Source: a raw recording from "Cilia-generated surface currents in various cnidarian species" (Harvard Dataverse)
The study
Live cnidarians of many groups (corals, anemones, corallimorpharians, zoanthids, octocorals, hydrozoans, scyphozoans, cubozoans, a staurozoan) were filmed with fluorescent beads to trace any water movement along the body surface, for a study of cilia-generated surface currents. There are usually three specimens or colonies per species; no treatments or controls are recorded.

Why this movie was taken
It is specimen #3 of Corynactis californica, a corallimorpharian: a skeleton-free polyp with knob-tipped tentacles around an oral disc (general knowledge). A concentrated suspension of 63-75 µm beads was applied, at an unrecorded time. Single view, magnified colour camera, red fluorescence lighting. Beads are bright dots, clumps or clouds, and discs when out of focus. Cilia are not labelled and no tissue stain is recorded; tints depend on lighting. Orientation is unknown; the black border is the edge of the optics. About 15 µm/pixel (inferred). 300 frames, 0.1668 s apart, 2.0 to 51.9 s of a 196 s video; one frame in 5 kept, margins cropped. Beads can also move by sinking, leftover flow or the animal's movements, and can stick in mucus; whole-view shifts and focus or brightness changes can come from camera or operator.

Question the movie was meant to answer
Do beads move relative to the animal's surface, and if so where, in which direction and how fast?

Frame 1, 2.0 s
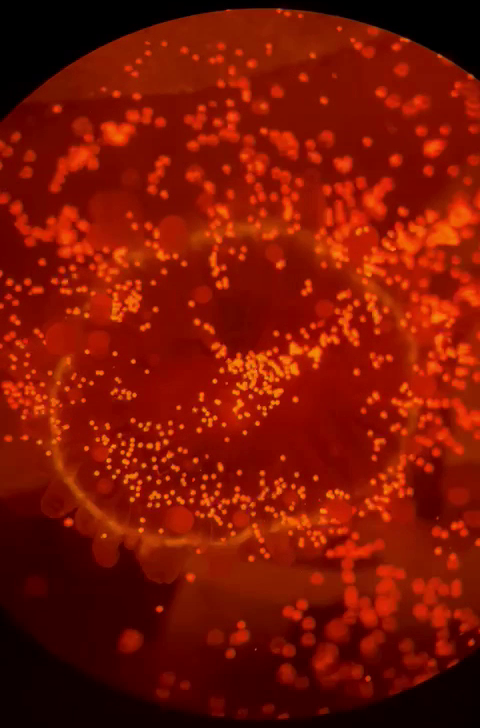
The animal is a single *Corynactis* polyp, seen roughly face-on with its oral disc open. A thin bright ring probably marks the disc margin, about 4.5-5.5 mm across at the inferred scale, and rounded, translucent bulges along one arc are probably tentacle tips (acrospheres) packed with stinging cells. Larger smooth discs around and inside the ring may be more tentacle knobs, or beads far out of focus.

In other anthozoans, the epidermis carries motile cilia beneath a mucus film. Their coordinated beating can drive water and particles toward the mouth (seen in black corals, PMC13319206) or outward for cleaning, while muscles bend the disc and tentacles much more slowly. The beads test whether this surface generates such transport; they report water or mucus movement, not the cilia themselves.

Beads have already reached the disc. Many are sharp, so they lie near the same focal plane as its surface, and they are uneven: a dense band runs from the margin to a central cluster, a looser scatter occupies one side, and other areas are nearly bare. The central cluster may lie near the mouth, but no opening is clearly resolved. This pattern could reflect ciliary sorting, mucus capture, or simply where the suspension settled; one frame cannot show flow. Blurred beads outside the ring lie at other depths and are poorer reporters of this surface.

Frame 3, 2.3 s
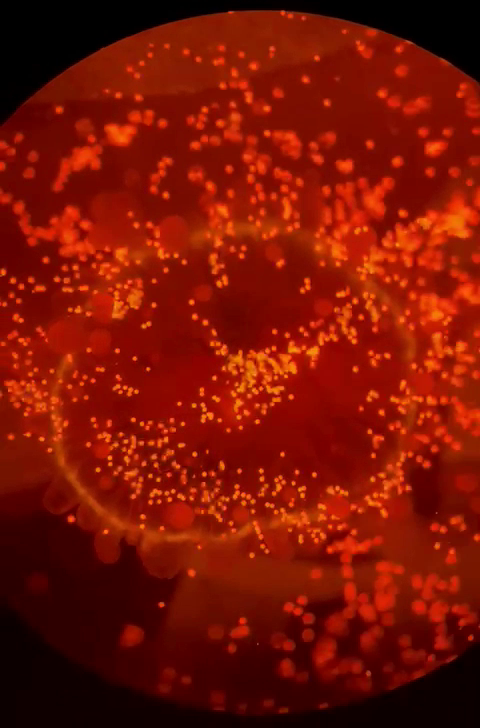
The polyp shows no detectable surface transport or muscular movement over this third of a second. The beads in the central cluster, in the band leading to the margin and in the scatter near the tentacle tips keep the same neighbours and the same positions relative to the disc margin. The small apparent shift draws the margin, the beads and the background slightly inward together while focus softens and recovers, so it comes from the camera refocusing, not from disc contraction or converging flow.

This sets only a loose limit. A steady current of about 0.2 mm/s would have carried a bead roughly its own diameter, which should be noticeable; slower ciliary creep would be hidden here. The in-focus beads are therefore probably resting on the epidermis or held in its mucus, rather than riding a fast current. Beating cilia remain possible, because mucus-bound or heavy beads may move very slowly or not at all.

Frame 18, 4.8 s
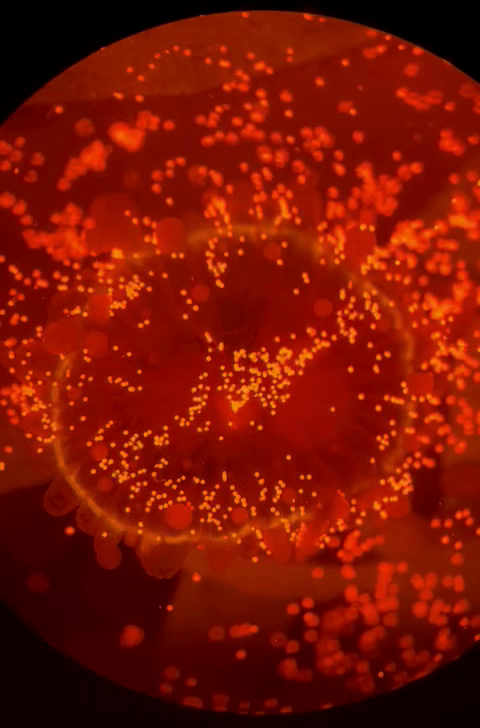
The polyp's disc now carries beads over its surface, and mostly outward. On the side holding the loose scatter, about three quarters of the beads move from the inner disc toward the margin at roughly 0.03-0.05 mm/s at the inferred scale. On the dense-band side beads move the other way, toward the centre, commonly at about 0.05 mm/s and up to 0.18 mm/s. The disc margin and most tentacle tips hold position, so muscular bending is not the main cause.

The outward tracks fan over a wide arc instead of running parallel, so one uniform leftover stream does not explain them. Outward ciliary beating, as in surface cleaning, could; so could beads sliding off a domed disc or water spreading away after bead delivery. Meanwhile the central cluster loosens and stretches along the line of the band. A small group between centre and margin hardly moves, probably caught in mucus.

Beyond the margin, some clumps drift roughly 0.2 mm/s past the tentacles while others lag. Being out of focus, they report water at another depth. My earlier suggestion that the in-focus beads were mostly held in place was too strong; many are mobile, just too slow to show in a third of a second.

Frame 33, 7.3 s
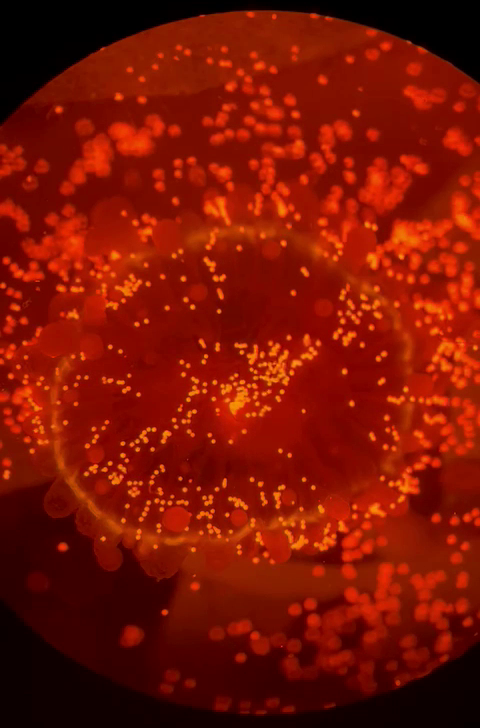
The disc surface moves beads inward on one side and outward on the other. The dense band has pulled away from the group near the margin, leaving a bare gap, while beads pack into a tight clump around the central spot. A short file on a neighbouring sector also advances toward the centre, at roughly 0.15 mm/s at the inferred scale for its leading bead. The margin and tentacle knobs largely hold position, so the disc is not simply contracting.

On the scatter side, most beads keep travelling outward at about 0.05 mm/s and begin to collect along the margin, emptying the zone between mouth and rim. A narrow oblique file there is the exception and edges toward the centre. The central spot is therefore a collecting site for some sectors only. It is probably the mouth or its raised lip, although no opening or ingestion is visible.

Cilia beating in different directions on different sectors could produce this split. A tilted or unevenly domed disc, which beads would run down, could look similar, and so could a broad leftover flow. Outside, the blurred clumps rearrange separately.

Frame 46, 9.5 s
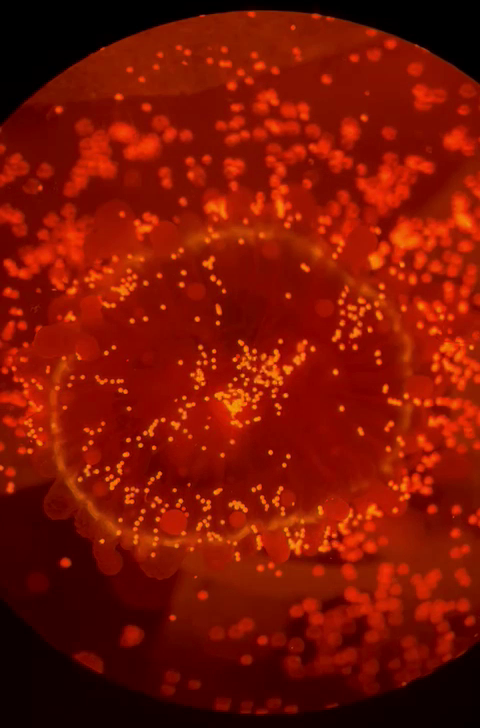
The polyp's disc gathers beads toward the centre along a few tracts while it clears them outward over much of the scatter side. The file from the margin advances at about 0.08 mm/s at the inferred scale, and the outer end of the dense band shortens toward the clump. One oblique file on the scatter side also edges inward, roughly opposite the band. Around it, about four fifths of the beads still move toward the margin at 0.04-0.05 mm/s, and their zone near the mouth is visibly thinner.

Two isolated beads cross a nearly bare flank toward the mouth region at almost 0.4 mm/s, several times faster than anything in the files. They probably ride a little higher, in water less slowed by the epidermis. Meanwhile, a lone bead next to the marginal file drifts mainly sideways.

Inward movement from opposed tracts, with outward movement between them, is hard to explain by one parallel stream. The steady, unpulsed pace while the margin and knobs hardly move argues against muscular contraction. Cilia with locally different beat directions would fit, though disc relief or decaying flow could contribute. The central clump tightens without visibly being swallowed, so the site's identity as the mouth remains an inference.

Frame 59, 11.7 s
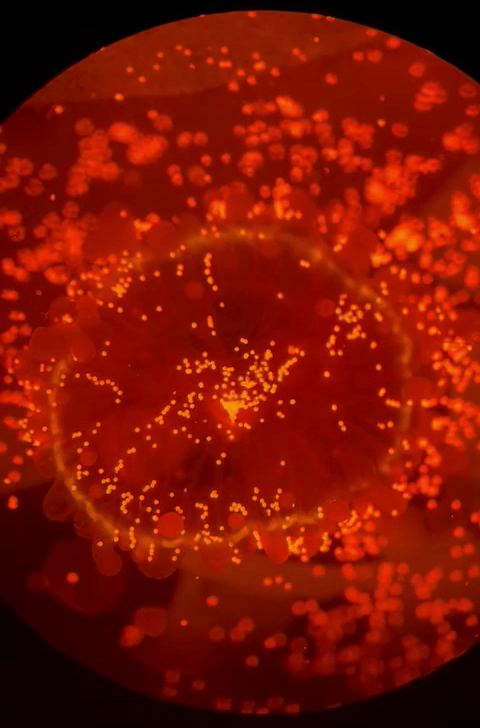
The central collection tightens from a loose clump into a compact wedge while the outer end of the dense band retracts toward it, yet the scatter side goes on clearing outward at about 0.04 mm/s at the inferred scale. Many of its beads now sit along the margin or just beyond it. In the file on the neighbouring sector, the inner beads advance at about 0.06 mm/s while the outermost lag, drawing that group into a thin radial line. Such strings could be beads held in mucus strands, or following narrow tracts between the mesentery attachments; neither is labelled.

The lone bead beside that file keeps sliding sideways. Another bead runs in from the bare flank at about 0.4 mm/s. One of the two I saw crossing there earlier slows as it reaches the side of the mouth region and stays outside, so arrival at the centre does not mean capture.

Below the disc, free beads outside drift in roughly the opposite direction to the lone bead, so water there moves independently of the surface. The stuck pair near the margin barely moves. No bead is visibly swallowed.

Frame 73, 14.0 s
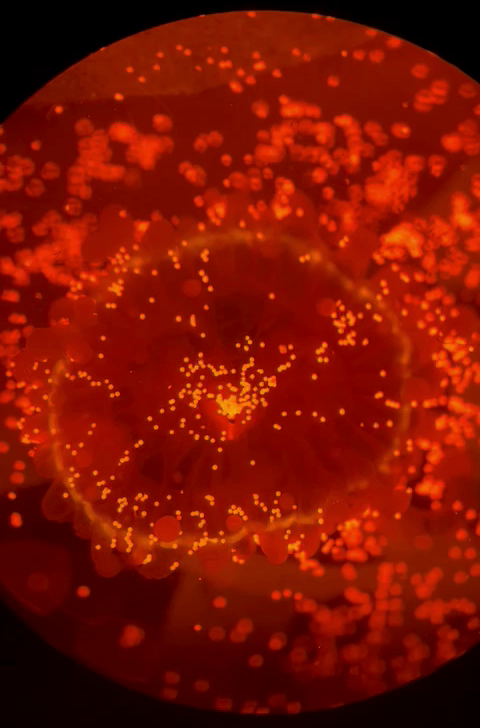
The disc still carries beads toward the centre from the side with the larger clustered group and outward over the scatter side. Beads peeling off the group's inner edge approach the mouth region at about 0.1 mm/s, at the inferred scale, while a lone bead in another sector passes beside the centre at about 0.15 mm/s. Across the centre, on the scatter side, about three quarters of the beads keep moving toward the margin at 0.03-0.04 mm/s, although the oblique file among them still edges inward. The lone bead I followed earlier keeps sliding sideways, and the marginal file now shifts sideways rather than advancing.

The margin stays put, so leaning alone cannot explain this. Inflow on one side with outflow on the other resembles a sweep across the disc, as leftover water movement could give, but the outflow fans over a wide arc and is slower than the inflow. Unequal ciliary drive, or beads moving down a tilted disc, remain alternatives.

A pale wedge beside the central clump becomes clearer, probably the raised lip of the mouth, though glow from deeper beads is possible. No swallowing is visible.

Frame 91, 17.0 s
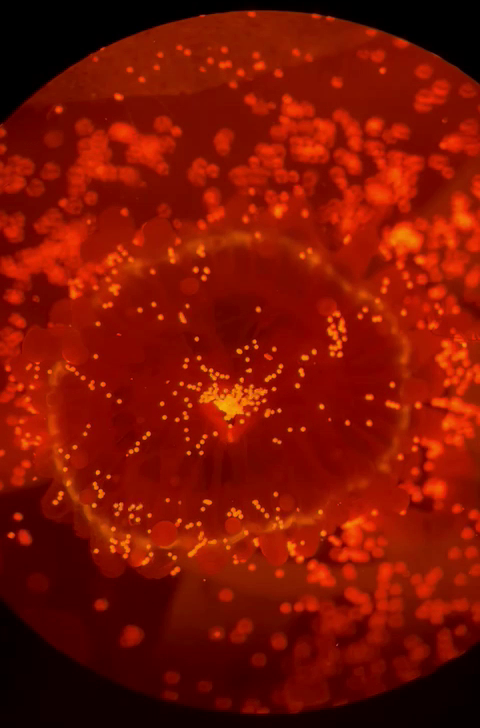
The disc again concentrates beads at the mouth region along opposed tracts. The loose halo of beads draws into a denser central clump, and the large group nearer the margin narrows into a compact column as its outer beads close up. On the opposite side the short oblique file advances inward, and on the bare flank isolated beads run in at about 0.2 mm/s at the inferred scale, while the margin holds still.

Convergence is still not general. Around that file, most scatter-side beads go on moving outward at about 0.03 mm/s and gather on the rim, where some have passed beyond it onto the tentacles. The disc is therefore concentrating one set of beads and shedding another. The marginal file I followed slips sideways and edges slightly back toward the margin.

This patchiness suggests local ciliary tracts or mucus strands, perhaps within a weak cross-current, though beads sliding over an uneven disc remain possible. The clump packs against one side of the pale wedge instead of spreading over it, as if held at a lip or in mucus. A tiny dark notch there might be the mouth, but no bead visibly enters.

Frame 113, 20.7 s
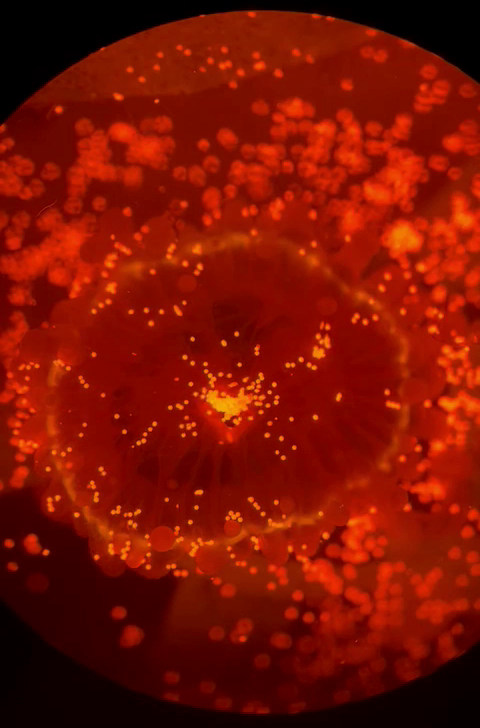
The disc keeps carrying material toward the mouth region, while the long outward movement on the scatter side dies away. There, the typical outward speed falls from about 0.03 to 0.01 mm/s at the inferred scale. A touching pair that had crept toward the margin turns back inward at about 18-19 s. That slowing could mean cilia changing their drive, the disc changing shape, or leftover flow running down.

Three isolated beads on the bare flank run inward at about 0.22 mm/s. The compact column advances as a unit at roughly a third of that speed and packs into a knot at its inner end, while the margin stays put. Slower travel of the packed group fits beads bound in mucus or dragging on the epidermis, with ciliary beating a plausible motor; a slope down a cupped disc could add to it.

A small elongated particle, unlike the beads, also travels inward, so transport is probably not peculiar to bead shape.

Local drift persists: near the centre one bead slips sideways while its former neighbours barely advance. The central clump fills more of the pale wedge and a dark notch remains beside it, strengthening the mouth interpretation, but no bead visibly enters.

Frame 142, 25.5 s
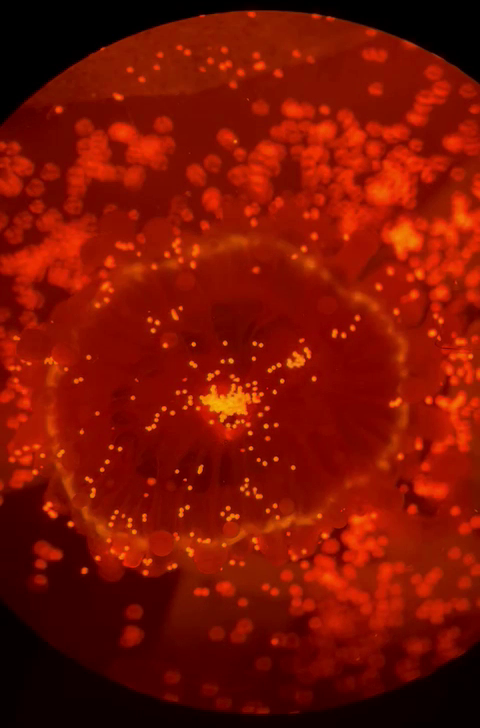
The polyp now carries beads inward from a wider arc of the disc, as the outward movement on the densely dusted marginal sector comes to a stop. Typical radial speed there falls to about zero by 23-25 s, with some beads still creeping out and others turning in. A touching pair in that sector travels toward the mouth region at about 0.07 mm/s at the inferred scale, and neighbouring beads leave the margin as a sparse train. The compact column on another side keeps a similar pace, while the margin and large tentacle knobs stay put, so contraction is not the motor.

The same beads reversing over the same patch of disc means the drive, the slope or the overlying water changed there. A reversal of ciliary effect is possible; a disc turning from domed to cupped, or fading leftover flow that unmasks a steady inward drive, would look alike.

The pair swings by roughly a quarter turn as it advances, suggesting shear or uneven drag rather than rigid carriage in one mucus sheet. Beads on and beyond the tentacle ring mostly linger, and a loose group just past the centre spreads slightly away from it. The central clump widens and crowds the dark notch, so arrival is clear but swallowing is not.

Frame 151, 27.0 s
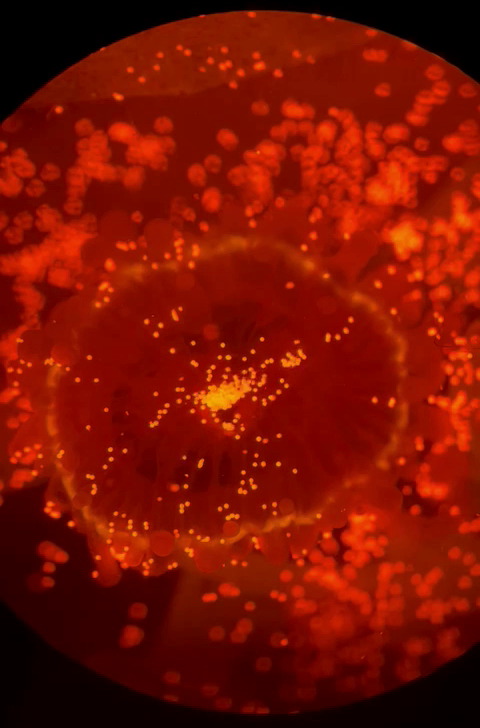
The mouth region now moves by itself. The small dark notch beside the central clump widens over about a second from 25.9 s into a clear opening, roughly 0.3 mm across at the inferred scale and ringed by beads. Between 26.7 and 27.0 s the clump beside it is drawn into an oblique wedge, leaving a small bead knot at the opening's far edge. The disc margin holds still, and this is faster than the steady surface transport, so the lip probably gaped and shifted by local muscle action, although a sliding mucus-bound clump could look similar. This supports a mouth here; beads may have entered, but none can be followed in.

Around it, slower inward delivery continues: the compact column and the touching pair advance at somewhat under 0.1 mm/s, while a bead breaks from a pair at the margin and runs inward at about 0.3 mm/s. Three blurred beads, probably higher in the water, cross the disc in roughly one shared direction at 0.3-0.5 mm/s. This suggests that a cross-current lies above a slower, mostly inward-moving surface layer, consistent with ciliary drive near the epidermis.

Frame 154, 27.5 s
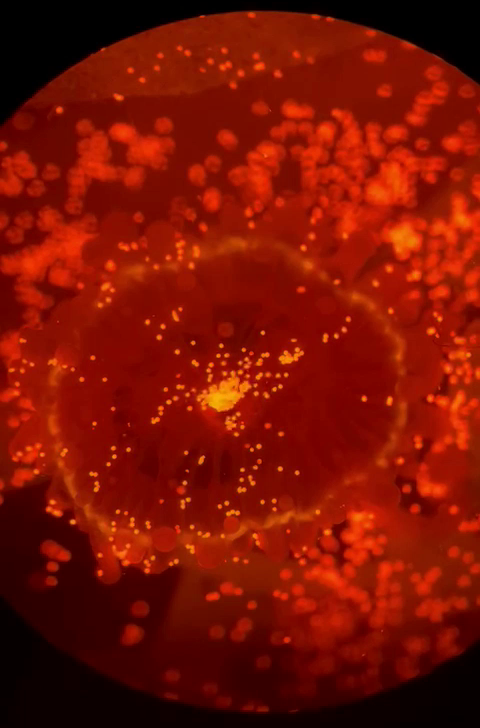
The mouth region keeps rearranging after the gape. The elongated clump rounds up against the pale wedge, the side of it facing the compact column frays into separate beads, and the small knot beyond the wedge loosens as the dark opening shrinks, all within about half a second. A brief refocus overlaps this, but the fraying outlasts it. With the disc margin still, this fits the lip closing or relaxing beneath beads only loosely bound by mucus, though shear at a meeting of inward flows could also break them apart. Swallowing remains unresolved.

Delivery stays brisk on some tracts: the bead that left the margin continues inward at about 0.3 mm/s at the inferred scale, and several beads from the opposite side approach at about 0.15-0.2 mm/s, while the column creeps at well under 0.1 mm/s. The fast bead travels against the drift of blurred beads above it, so that overlying current cannot be carrying it. Near-surface ciliary transport is the better candidate, with rolling down a cupped disc still possible.

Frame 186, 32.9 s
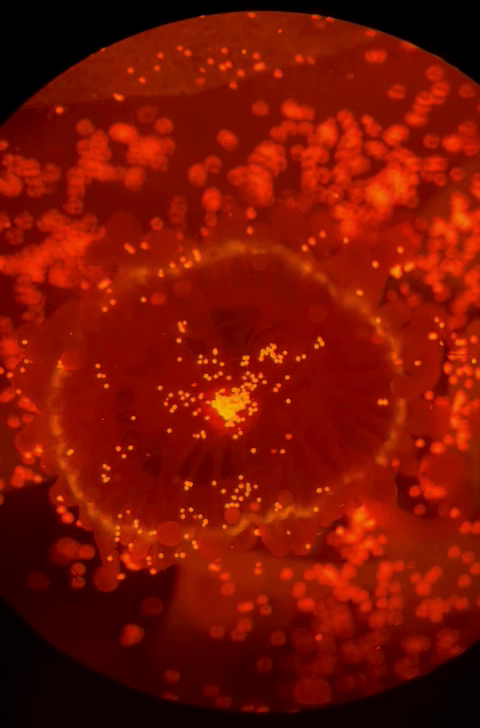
The disc now feeds the mouth region from most directions, the widest convergence so far. Even the sector that had been clearing beads outward delivers inward, most clearly at about 28-29 s, when three fifths of its beads move toward the centre at a typical 0.02 mm/s at the inferred scale. The touching pair advances at about 0.08 mm/s, the column knot at only about 0.05 mm/s, and beads trailing it catch up. The bead from the margin averages about 0.2 mm/s, so its initial 0.3 mm/s was not sustained.

One loose group near the margin still slides sideways and slightly outward, then bunches. A uniformly cupped disc would not roll beads outward, so local ciliary direction or a cross-current is likelier there.

The central clump settles over the pale lip as a compact wedge without an obvious gape; it does not clearly shrink, so swallowing remains unproven.

Beyond the margin, a bead clump among the tentacles jumps about 0.5 mm toward the disc within roughly half a second, at about 31.2-31.6 s, sharpening as it goes, and nearby knobs change position. A tentacle probably bent by muscle action, far faster than the steady disc transport, though a clump slipping loose could look similar.

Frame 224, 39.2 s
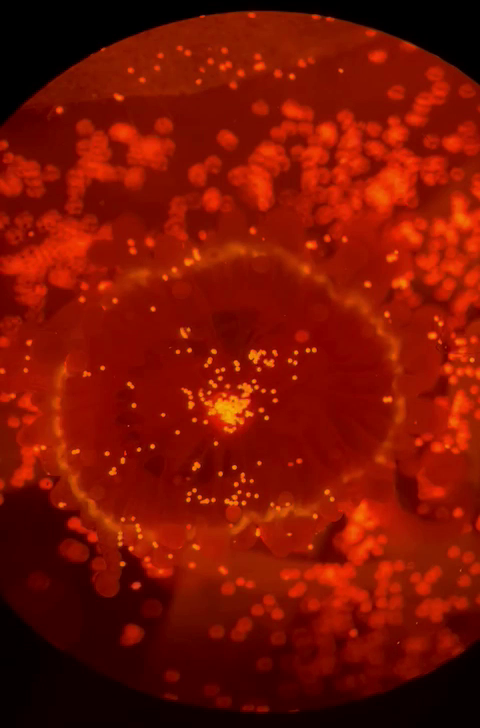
The disc keeps delivering beads toward the mouth region, but more slowly, and most disc beads now hardly move. On the sector opposite the compact column, several separate beads move inward at about 0.07-0.09 mm/s at the inferred scale. The touching pair and its neighbours go slightly slower. The column knot makes only about 0.04 mm/s, much of it sideways, so its gain toward the mouth is small. Near the densely dusted margin, beads on one flank move inward while their neighbours lag, leaving a row roughly parallel to the margin. This again suggests that drive or mucus drag differs locally.

A blurred bead crosses the disc at about 0.4 mm/s, almost opposite to the column knot. This strengthens the two-layer picture: that overlying current cannot be pushing the knot. Near-surface cilia remain the likelier motor, though sliding down a cupped disc could contribute.

The central clump becomes grainier at its edge without a visible gape or clear loss of beads, so swallowing is still unproven. Along one arc of the margin, dark gaps open beside the tentacle knobs, probably because tentacles shifted or shortened.

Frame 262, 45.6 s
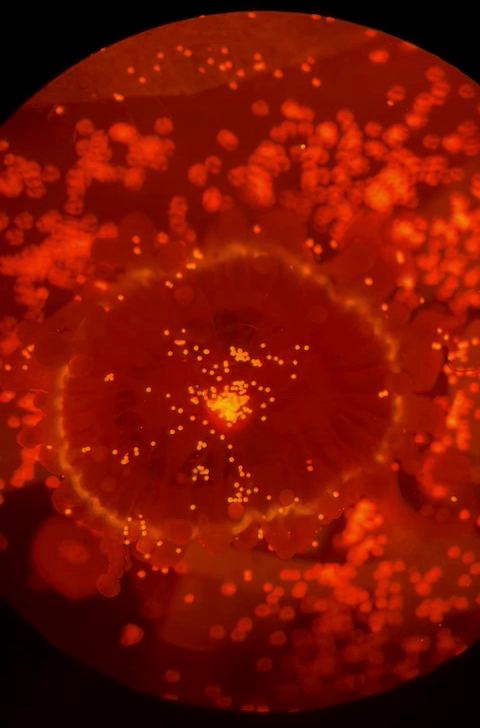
The disc still draws beads toward the mouth region on two sectors, now at a slow 0.06-0.08 mm/s at the inferred scale. Near the densely dusted margin, the lagging row follows its leading pair inward and packs into a compact cluster. On the adjoining sector, a marginal pair catches a stalled bead, and the three creep on together. Such sticking fits mucus binding beads above beating cilia, though slow rolling down a cupped disc could look similar.

Convergence fails elsewhere: the column knot slides sideways by about 0.25 mm, gaining almost nothing toward the mouth, so its inward transport has now stopped. The blurred bead overhead leaves in nearly the opposite direction at about 0.4 mm/s, so that overlying current is not pushing the knot. An oblique ciliary tract or a near-surface eddy may be.

The margin holds still, and the central clump shows no clear gape or loss. The broad disc drifting past the long tentacle is probably a far-out-of-focus bead, not swelling tissue.

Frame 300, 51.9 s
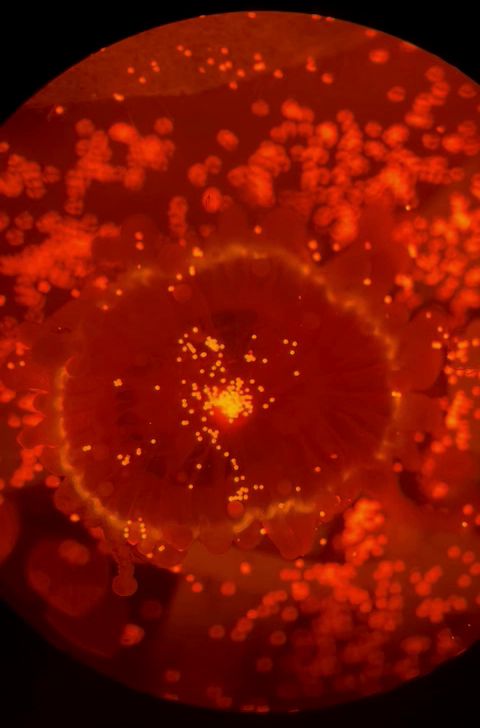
The disc carries its densely dusted sector's bead cluster to the edge of the mouth-region pile, but fails to deliver beads elsewhere. The cluster moves about 0.1 mm/s at the inferred scale, loosening into a string as rear beads lag near the margin. That shearing suggests uneven drive or mucus binding rather than one rigid sheet.

On the opposite side, the column knot again slides sideways and now slightly away from the mouth, while beads across from it approach it. These opposed paths, with the margin still, fit local ciliary tracts or a small near-surface eddy better than a slope. A pair near another margin edges outward onto the ring. The trio I described as creeping inward has essentially stalled, probably in mucus.

The long tentacle swings its knob about 0.3 mm sideways around a steadier base, mostly at 47-49 s. Blurred discs beside it drift the opposite way, so muscle bending is likelier than drag. The central pile shifts, exposing some pale lip, without a clear gape or visible swallowing.

